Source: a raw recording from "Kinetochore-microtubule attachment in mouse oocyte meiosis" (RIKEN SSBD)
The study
The authors ask how the stability of attachments between kinetochores and microtubules is regulated in space and time during meiosis I in mouse oocytes, looking at kinases and at the phosphatase PP2A.

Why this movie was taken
It is one of a set of similar recordings of oocytes expressing different PP2A regulatory subunits (B55, PR72 or B56), each fused to three mEGFPs, so their localizations can be compared. Here the subunit is B55, according to the folder name. Left panel: confocal fluorescence, a maximum projection of 17 planes 1.5 µm apart, so depth is lost; green is the B55 fusion, magenta is H2B-mCherry (chromosomes). Right panel: transmitted light, middle plane only. Field 30 µm, 0.068 µm per pixel; 57 frames about 15 min apart, 0 to 839.2 min. The stage at the first frame is not recorded, and no treatment is stated. Jumps of the whole field are probably the microscope re-centring on the chromosomes. Images are smoothed, gamma 0.8, with one fixed contrast per channel for this movie, so a weak channel may show mostly background; bleaching is uncorrected. The recording was not chosen for its content and may be uneventful.

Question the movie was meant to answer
Where is the B55 fusion in the oocyte over time, relative to the chromosomes?

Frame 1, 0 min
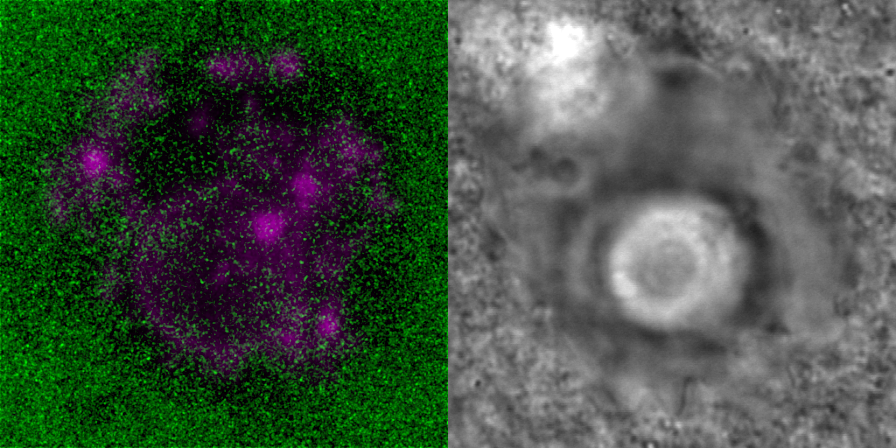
This is a mouse oocyte still held in prophase of meiosis I, with its large nucleus, the germinal vesicle, intact. In the transmitted-light plane the nucleus is a smooth area, roughly 20 µm across, set in granular cytoplasm and holding a prominent round nucleolus. The homologous chromosomes are already paired and recombined but not yet condensed: H2B-mCherry forms diffuse clouds, some spread around the nucleolus, with a few compact bright foci that are probably clustered pericentromeric heterochromatin.

When such oocytes resume meiosis, Cdk1 activation breaks down the nuclear envelope, chromosomes condense into bivalents, and a spindle assembles without centrioles. Kinetochores must then hold microtubules firmly, yet release wrong attachments. Aurora kinases favour release; phosphatases such as PP2A can oppose them, and the regulatory subunit helps decide where PP2A acts. In other work B56 is the subunit recruited to kinetochores and centromeres, whereas B55 is linked more to removing Cdk1 phosphorylations. This recording asks where B55 goes.

For now the B55 fusion is mostly cytoplasmic: its grainy signal drops across the nucleus and shows no enrichment on chromatin foci. The envelope therefore appears to keep most of it out. The sparse grains over the nucleus could be noise or cytoplasm captured by the projection, so a small nuclear pool cannot be excluded.

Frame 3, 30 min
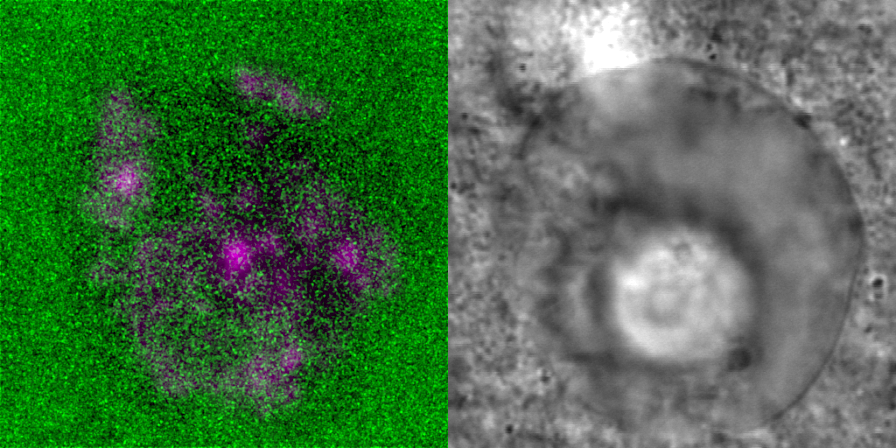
The oocyte is still in prophase arrest, or at least has not yet broken down its nucleus. The germinal vesicle keeps a thin, sharp envelope along much of its border, and the nucleolus remains large and round. On the opposite side the border is less distinct, with cytoplasm-like texture beside it; the envelope may be tilted or folded there, and one optical plane cannot show whether it is loosening.

The chromosomes have not condensed into separate bivalents. H2B-mCherry still marks diffuse clouds, a rim around the nucleolus and a few compact foci, whose positions shift modestly, probably through chromatin movement or nuclear rotation.

The B55 fusion brightens step by step in the cytoplasm, perhaps because new protein is still being made, although a change in imaging depth could contribute. It rises faster over the nucleus: displayed signal there goes from about a quarter of the cytoplasmic level to about half, mostly between 15 and 30 min, and unevenly, with one side still dark and the side with the indistinct border filling in. Exclusion is therefore partial and weakening rather than steady. Early leakage through the envelope would do this, but cytoplasm captured above or below the nucleus could too, and chromatin gains no matching B55 foci.

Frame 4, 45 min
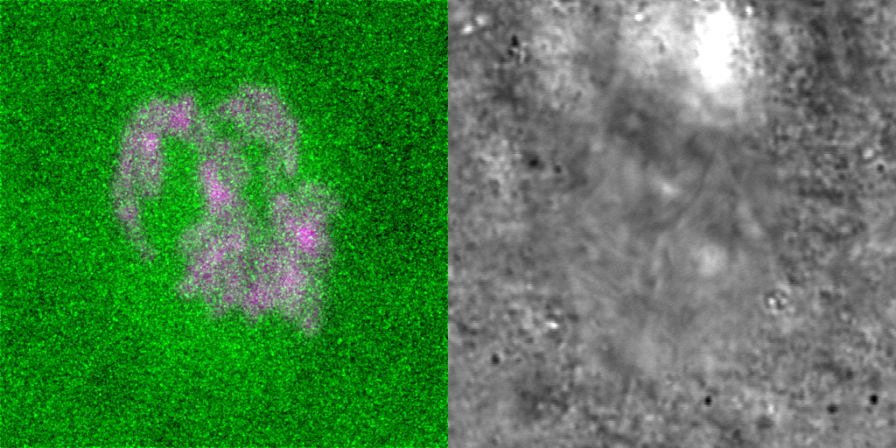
The oocyte has resumed meiosis: its germinal vesicle broke down within this 15-minute interval. The smooth envelope and large nucleolus are both gone, leaving a granule-poor zone crossed by fine lines, possibly folded envelope remnants. Cdk1 activation is the likely driver, since it phosphorylates lamins, pore proteins and nucleolar components. The arrest suggested at 30 min was therefore probably already ending, and the indistinct border could have been an early sign.

The chromosomes have drawn together from a spread of about 20 µm to about 15 µm. H2B-mCherry now outlines thicker, better-bounded masses with a few bright foci, but individual bivalents cannot yet be resolved, so condensation is incomplete.

B55 has not only lost its exclusion but overshot: its signal between the chromatin masses is now about a fifth brighter than in cytoplasm farther out, so the former nuclear space has turned from the dimmest place in the field to the brightest. Free entry through a broken envelope into a region still poor in organelles could explain this, as could loose binding to released nuclear material. The excess lies between the masses and drops slightly over chromatin, without distinct foci, so it does not look like recruitment to chromosomes.

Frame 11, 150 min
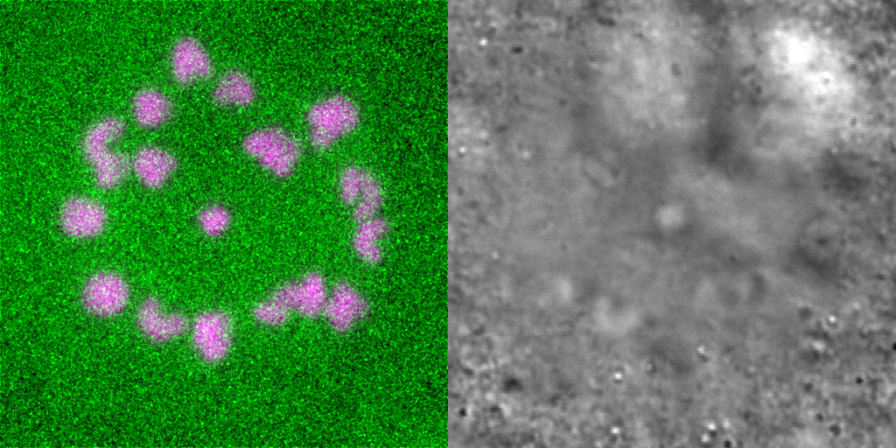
The oocyte has moved into prometaphase I: chromosomes first individualized, then spread outward. H2B-mCherry masses thickened by 60 min and separated into compact rods and curves by 75 min, presumably bivalents held by chiasmata; some of the expected 20 overlap in projection. Their spread grew from about 15 to about 20 µm over those 15 minutes. Then, more slowly, most left the middle, giving a ring about 22 µm across with a few still inside.

A growing ball of microtubules probably pushes the bivalents outward. In other mouse oocytes an equatorial belt is present 30–120 min after nuclear breakdown (PMC6680117); this may be that belt seen roughly end-on. Microtubules are unlabelled, but the granule-poor zone persists, which fits a spindle area excluding organelles.

Thin curved boundaries still visible at 60–75 min suggest that the envelope had become leaky by 45 min but lingered as remnants.

B55 evens out as its excess over the former nucleus fades, then takes a shallow pattern of its own. By 120–135 min it is highest among the ring's bivalents, roughly a tenth lower in the middle, where the microtubule ball should be, and lower again farther out; at 150 min the central dip has nearly gone. Bivalents carry no paired kinetochore-like foci.

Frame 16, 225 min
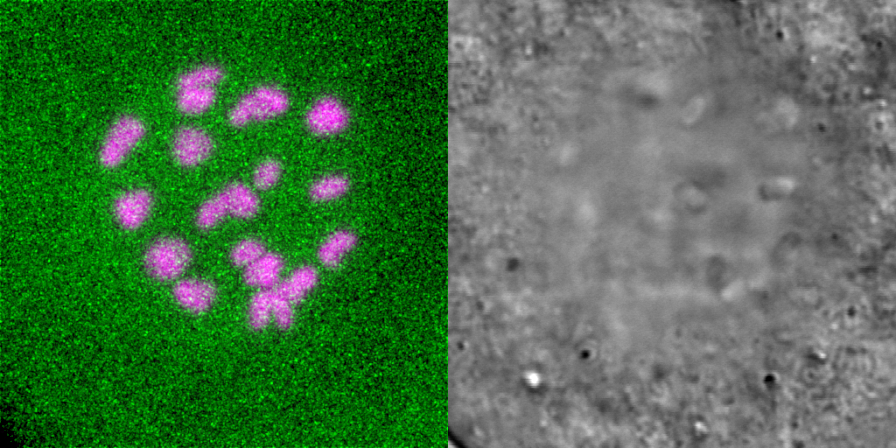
The oocyte is still in prometaphase I, with no metaphase plate. Its bivalents have drawn inward, and the open belt is being lost. By 165–180 min several bivalents lay inside the ring; from 195 to 225 min the whole set tightened from about 20 to about 18 µm, now scattered across that area with some clustered at one side. Microtubules capturing bivalents and reorganizing toward bipolarity probably pull them in, though a tilting belt could look similar in projection. Bivalents also look brighter and more compact, consistent with continued condensation.

The granule-poor zone is now a clear, rounded area with coarse cytoplasm around it, supporting a spindle region that keeps organelles out.

B55 remains without kinetochore-like foci, but it is not evenly spread. Its overall signal falls, perhaps from bleaching or altered depth, yet the space between the bivalents is about 30% brighter than cytoplasm a few micrometres outside the array, and the slight dip seen in the ring's centre has filled in. Bivalents themselves are a little dimmer than the space around them. The excess therefore belongs to the forming spindle region, not to chromosomes; organelle exclusion, cell geometry or weak spindle binding could each produce it. The cell edge entering the field does not by itself show spindle migration.

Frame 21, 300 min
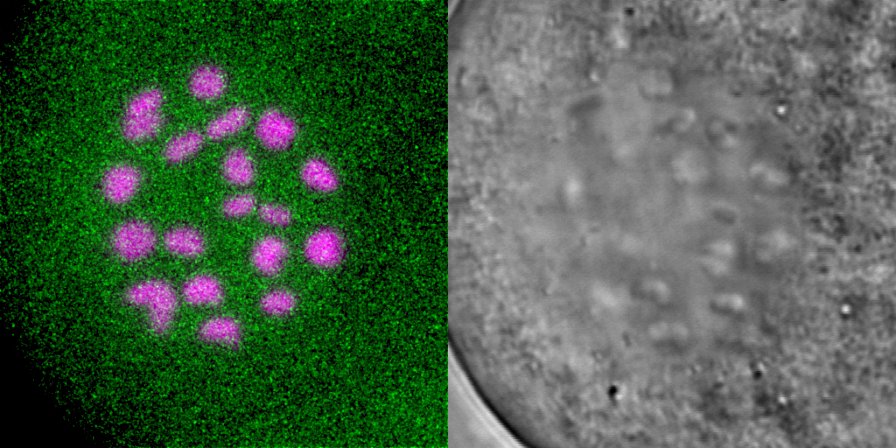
The oocyte has spaced its bivalents out into a broad, single-layered array, and this may be a forming metaphase plate seen from a spindle pole. The cluster at one side loosened by 240–255 min, and about 18 H2B-mCherry masses are now distinct, two of them large enough to be overlapping pairs, which fits the expected 20 bivalents. More bivalents also lie in the single transmitted-light plane than at 225 min, as alignment would predict, although a focus shift could add to this. "No metaphase plate" at 225 min was therefore too firm, since projection hides depth.

The inward tightening has stopped: the set became oval, roughly 16 by 20 µm, while bivalents kept shifting positions, probably as kinetochores exchange attachments.

B55 still forms no foci on bivalents. Its diffuse signal is clearer in the organelle-poor spindle zone than farther out, perhaps simply from greater accessible volume there.

The chromosomes are a few micrometres nearer the cell edge; migration, rotation or a changed plane are all possible.

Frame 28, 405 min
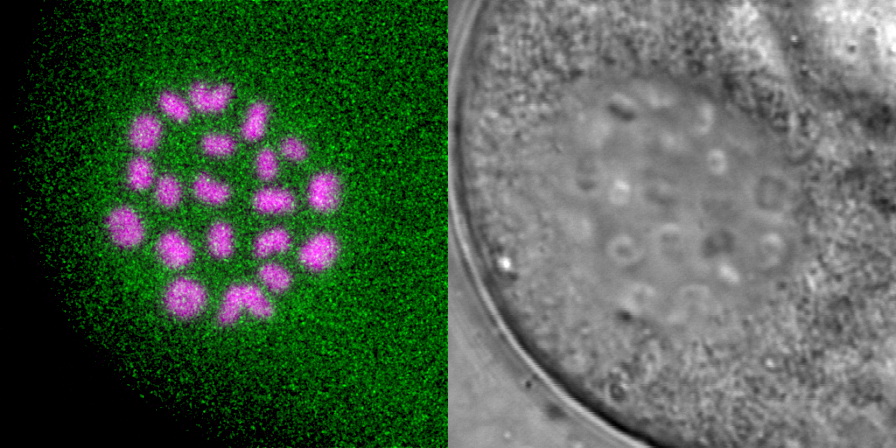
The oocyte is settling toward metaphase I, with all 20 bivalents now visible and still unseparated. Twenty distinct H2B-mCherry masses lie in one layer at 360 and again at 405 min, supporting the idea that this is a plate seen from a spindle pole. The large V-shaped mass at 300 min stays intact and is needed to reach 20, so it is probably one open-armed bivalent rather than two overlapping ones.

Bivalents shifted past one another by about 1 µm per interval until about 330–345 min, then largely kept their places, with smaller shifts and turns. The array narrowed slightly to about 16 by 16 µm. Kinetochore attachments are probably becoming more stable, although orientation and tension cannot be read here. About six hours after nuclear breakdown, the absence of anaphase is normal for mouse oocytes.

B55 forms no kinetochore-like foci, so stabilization proceeds without visible B55 recruitment there. That absence carries weight, because a B56 fusion recorded in the same way shows about 40 sharp foci on the bivalents before anaphase. B55 instead stays about 30% brighter in the spindle zone than in deeper cytoplasm just outside it. Organelle exclusion alone is not a full answer: a PR72 fusion is dimmer, not brighter, in the corresponding zone of its own oocyte. The array lies slightly nearer the cortex, but a changed focal plane could contribute.

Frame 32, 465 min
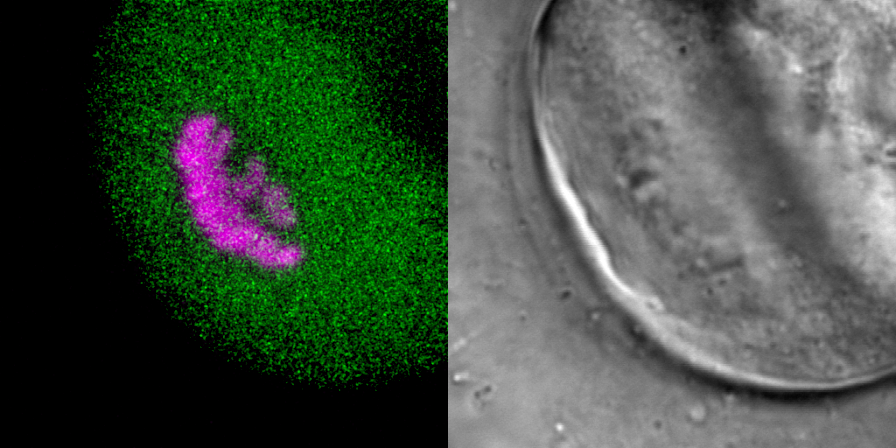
The oocyte has gone through anaphase I and is dividing. The 20 bivalents held their plate until 435 min, elongating slightly; by 450 min the chromosomes formed two groups about 15 µm apart, with a rounded lobe bulging beside a furrow-like boundary, probably the first polar body forming. This abrupt switch, about 6.5 h after nuclear breakdown, fits APC/C activation: cyclin B1 and securin are destroyed, and separase cuts arm cohesin so homologues part. The earlier end-on plate implies that the spindle or whole oocyte tipped, bringing the division axis partly into view.

By 465 min one H2B-mCherry set has packed into a dense crescent near the cell surface, with dimmer pieces alongside. Whether it belongs to the oocyte or polar body is unclear; the other set is not visible, so equal segregation cannot be checked.

B55 remains diffuse, without chromosome foci. PP2A-B55 could still reverse Cdk1 phosphorylations from the cytoplasm, but activity is not reported here.

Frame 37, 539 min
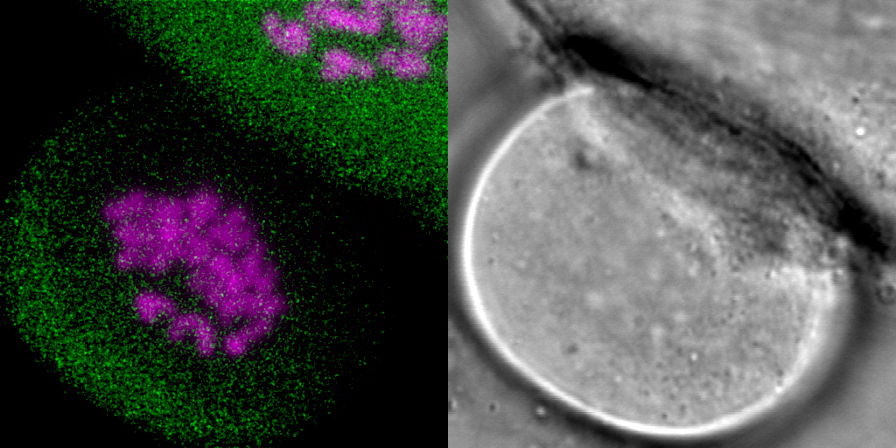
The oocyte has completed the visible separation of its first polar body, and its chromosomes have stayed condensed. The rounded cell, about 25 µm across, is the polar body. By 539 min it lies against the larger oocyte, which carries its own chromosomes. This settles the question at 465 min: the dense crescent was the polar body's set.

That set appeared as a packed ring or disc, about 10 µm wide, through 510 min, perhaps the crescent turned face-on. It then loosened to about 12 µm, and lumps resembling single chromosomes reappeared. The oocyte's visible chromosomes are also separate, and no interphase-like nucleus appears in either cell. Renewed Cdk1 activity, which in other oocyte studies drives entry into meiosis II without interphase, probably explains this.

B55 forms no chromosome foci in either cell. Its signal around the polar body's chromosomes falls from 510 min and drops steeply in the last interval, to about a quarter of the oocyte's, while H2B-mCherry there loses only about a fifth and keeps sharp edges. Changed depth alone would not easily dim the two so unequally, so the polar body is probably losing soluble protein. Some B55 remains along its far side, however, so shading by the neighbouring oocyte may contribute.

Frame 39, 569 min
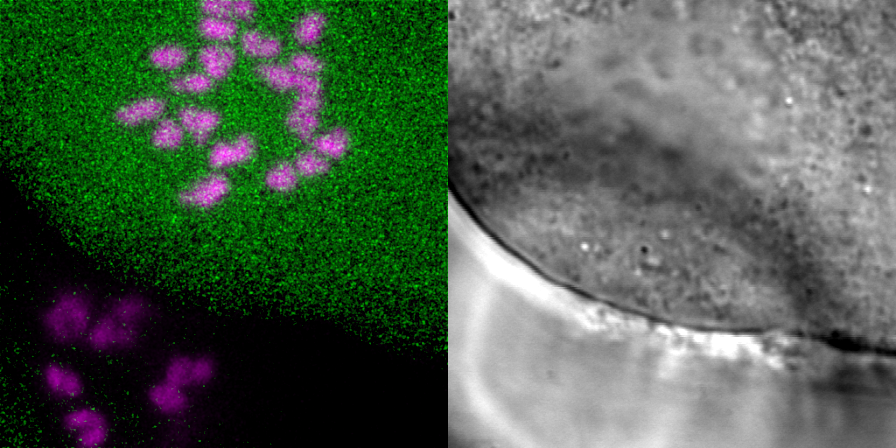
The oocyte has moved into what looks like prometaphase II, its chromosomes now individually resolved around a mostly open centre. At 554 min many still touched in a tangled chain. By 569 min H2B-mCherry shows about 20 compact bodies, each 2–3 µm long and spread over about 15 µm. These are presumably dyads, each a pair of sister chromatids, and microtubules of the new spindle are probably spacing them out. In other mouse oocytes prometaphase II begins about 80 min after anaphase I starts and lasts about 70 min (PMC6680117), which fits the timing here. The array could also be a metaphase II plate seen end-on. The count fits equal segregation, which could not be checked at 465 min, but touching bodies and the cut-off edge keep it approximate.

The polar body's chromosomes also loosen, from a packed mass into an open ring of lumps at 554 min, then a few dim pieces as part of the set leaves view. They show no return to an interphase nucleus.

B55 fills the oocyte cytoplasm without foci on the dyads. It falls nearly to background in the polar body, although the chromosomes there keep about half or more of the oocyte's H2B-mCherry brightness. A stack moving toward the oocyte explains some of this, but loss of soluble protein from a deteriorating polar body is the likelier main cause.

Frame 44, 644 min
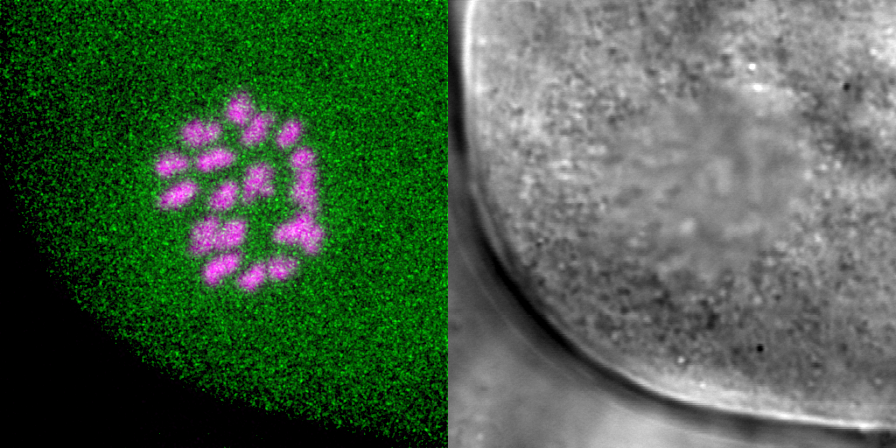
The oocyte is gathering its dyads into a tighter, more evenly filled array, probably a metaphase II plate forming and seen end-on. The dyads drew in from about 15 to 13–14 µm across by 584 min, filled the open centre by 599 min, then mostly shuffled and turned in place. By 644 min the array is an oval of about 11 by 13 µm with roughly 20 bodies, some touching. This supports reading 569 min as prometaphase II rather than a finished plate.

Opposing pulls from microtubules on sister kinetochores probably centre the dyads, though tilt could add to the late narrowing. The organelle-poor spindle zone becomes rounder, and chromosome-like shapes lie together in its single plane, as a plate would. No sisters visibly separate; in other oocytes, APC/C inhibition by Emi2 holds this stage until fertilization.

B55 makes no foci on dyads, so congression proceeds without visible recruitment to them. Its signal does not fall: around the dyads it rises slightly as they gather, and by 644 min the space between them is about a quarter brighter than deep cytoplasm just outside the array. The spindle-zone excess seen in meiosis I is therefore present again around the new spindle. The polar body leaves view as the field shifts, so its later fate cannot be followed.

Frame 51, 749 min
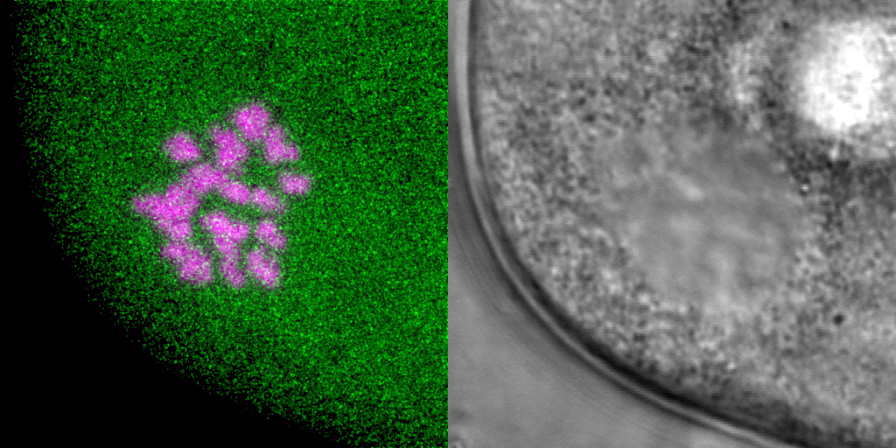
The oocyte is holding its dyads in meiosis II without separating sisters. At 749 min the array is an irregular oval of about 11 by 13 µm with many bodies touching, much as at 644 min. Its outline stretched to about 12 by 15 µm at 719 min, with a few dyads toward the margin, and was compact again by 734 min, so the gathering described at 644 min has not continued.

The dyads still shift, seemingly more than the bivalents did late in meiosis I, although touching bodies make them hard to follow one by one. In other mouse oocytes stable kinetochore attachments form by the end of prometaphase II and are kept through metaphase II (PMC6680117), so a rocking spindle that changes how dyads overlap in projection is a likelier cause than wholesale exchange of microtubules. This fits late prometaphase or metaphase II, but an end-on projection cannot confirm alignment along the spindle. The rounded organelle-poor zone persists, suggesting an intact spindle.

B55 shows no foci on dyads and is only about a tenth brighter in the spindle zone than outside. A bright round body comes into view in the transmitted-light plane as the field shifts. Similar round bodies lie in sibling oocytes from prophase onward, so it is more likely a droplet left by injection than a vacuole made at this stage.

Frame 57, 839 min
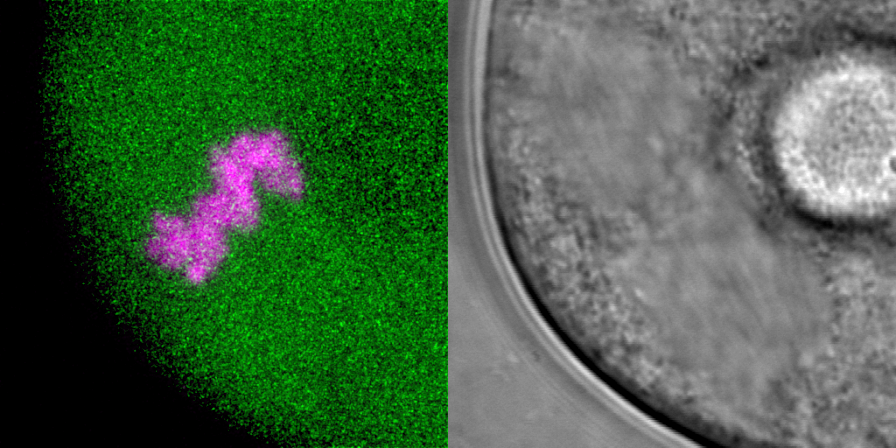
The oocyte now shows its metaphase II plate almost edge-on, because the spindle, or the whole oocyte, has turned. From 764 min the dyad array narrowed across one axis, bent into a chevron at 794 min, broadened somewhat at 824 min, and by 839 min is a kinked band about 12 µm long and 4–6 µm thick. Meanwhile the organelle-poor zone lengthened perpendicular to the band, extending on both sides and running along the nearby cortex, as a bipolar spindle in side view would. Congression alone would not explain this elongation, so the new view supports the end-on reading and rocking spindle proposed earlier, though some real alignment may contribute. The kinks suggest residual tilt or imperfect alignment.

No two sister sets separate, consistent with metaphase II arrest. B55 still forms no kinetochore foci and is not enriched on the plate. The side view instead shows it in two lobes, one over each half of the spindle, with a drop of about a quarter across the chromosomes between them. The earlier excess around the chromosomes is therefore spindle-zone signal seen end-on. Whether B55 binds spindle material or simply occupies space left free by organelles cannot be told. Its signal is also weaker at the sharp-edged round body, which fits a droplet that excludes cytoplasm.

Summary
The oocyte links nuclear breakdown, spindle-driven chromosome movement and two successive divisions, presumably through rises and falls in Cdk1 activity. At 0–30 min it was in prophase, with B55 largely kept out of the germinal vesicle, less strictly by 30 min. By 45 min the nucleus and nucleolus had broken down and B55 filled the former nuclear space, briefly above the cytoplasmic level. Bivalents individualized by 75 min, spread into a ring by 150 min, drew inward by 225 min, and settled by 345–405 min into a single layer of 20, probably a metaphase I plate seen end-on. Anaphase I fell between 435 and 450 min, and the first polar body was separate by 539 min. Chromosomes stayed condensed, with no interphase nucleus. About 20 presumed dyads were resolved at 569 min and gathered by 644 min. By 839 min they formed a kinked band seen nearly edge-on, probably metaphase II. Sister sets did not separate. Microtubules, kinase activity and attachment stability were not imaged and are inferred.

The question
The B55 fusion is mainly cytoplasmic, stays off the chromosomes, and is modestly enriched in the spindle zone. Before nuclear breakdown it is low in the nucleus; at 45 min the space between chromatin masses is about a fifth brighter than cytoplasm farther out. From 225 min the organelle-poor spindle zone is about a quarter to a third brighter than deep cytoplasm beside it, more weakly so late in meiosis II. At 839 min the side view resolves this into two lobes over the spindle halves, with a drop of about a quarter over the chromosomes. No chromosomal or kinetochore-like foci appear in either meiosis. A B56 fusion recorded in the same way shows about 40 foci on metaphase I bivalents, so the movie answers clearly for enrichment of that kind, and only partly for weak or brief binding. The spindle-zone excess is less certain in cause: two of three sibling B55 oocytes show it, one does not, and a PR72 fusion is dimmer there. Organelle exclusion, imaging depth or weak spindle binding remain possible. PP2A activity is not reported, and tagged protein may differ from endogenous B55.

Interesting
First, the polar body lost nearly all its B55 signal between 510 and 569 min, while its H2B-mCherry kept half or more of the oocyte's brightness. Changed depth and shading contribute, but soluble protein was probably lost, through leakage or degradation; other work also describes the first polar body as deteriorating (PMC6680117). Confidence is moderate; full-depth stacks with an inert mEGFP and a membrane-integrity dye would test this.

Second, B55 gathers in the spindle zone although it ignores kinetochores, and does so in both meioses. It may bind spindle material or only occupy organelle-free space. Confidence is moderate for the pattern and low for the cause; an inert mEGFP of similar size in the same oocyte, with labelled microtubules and microtubule removal, would separate these.

Third, the meiosis II array turned from end-on to nearly edge-on between 764 and 839 min, as the organelle-poor zone lengthened beside the cortex. Reorientation is fairly convincing, but whether the spindle or the whole oocyte turned is unknown. Labelled microtubules plus cortical landmarks would tell, and actin inhibition could then test the mechanism.

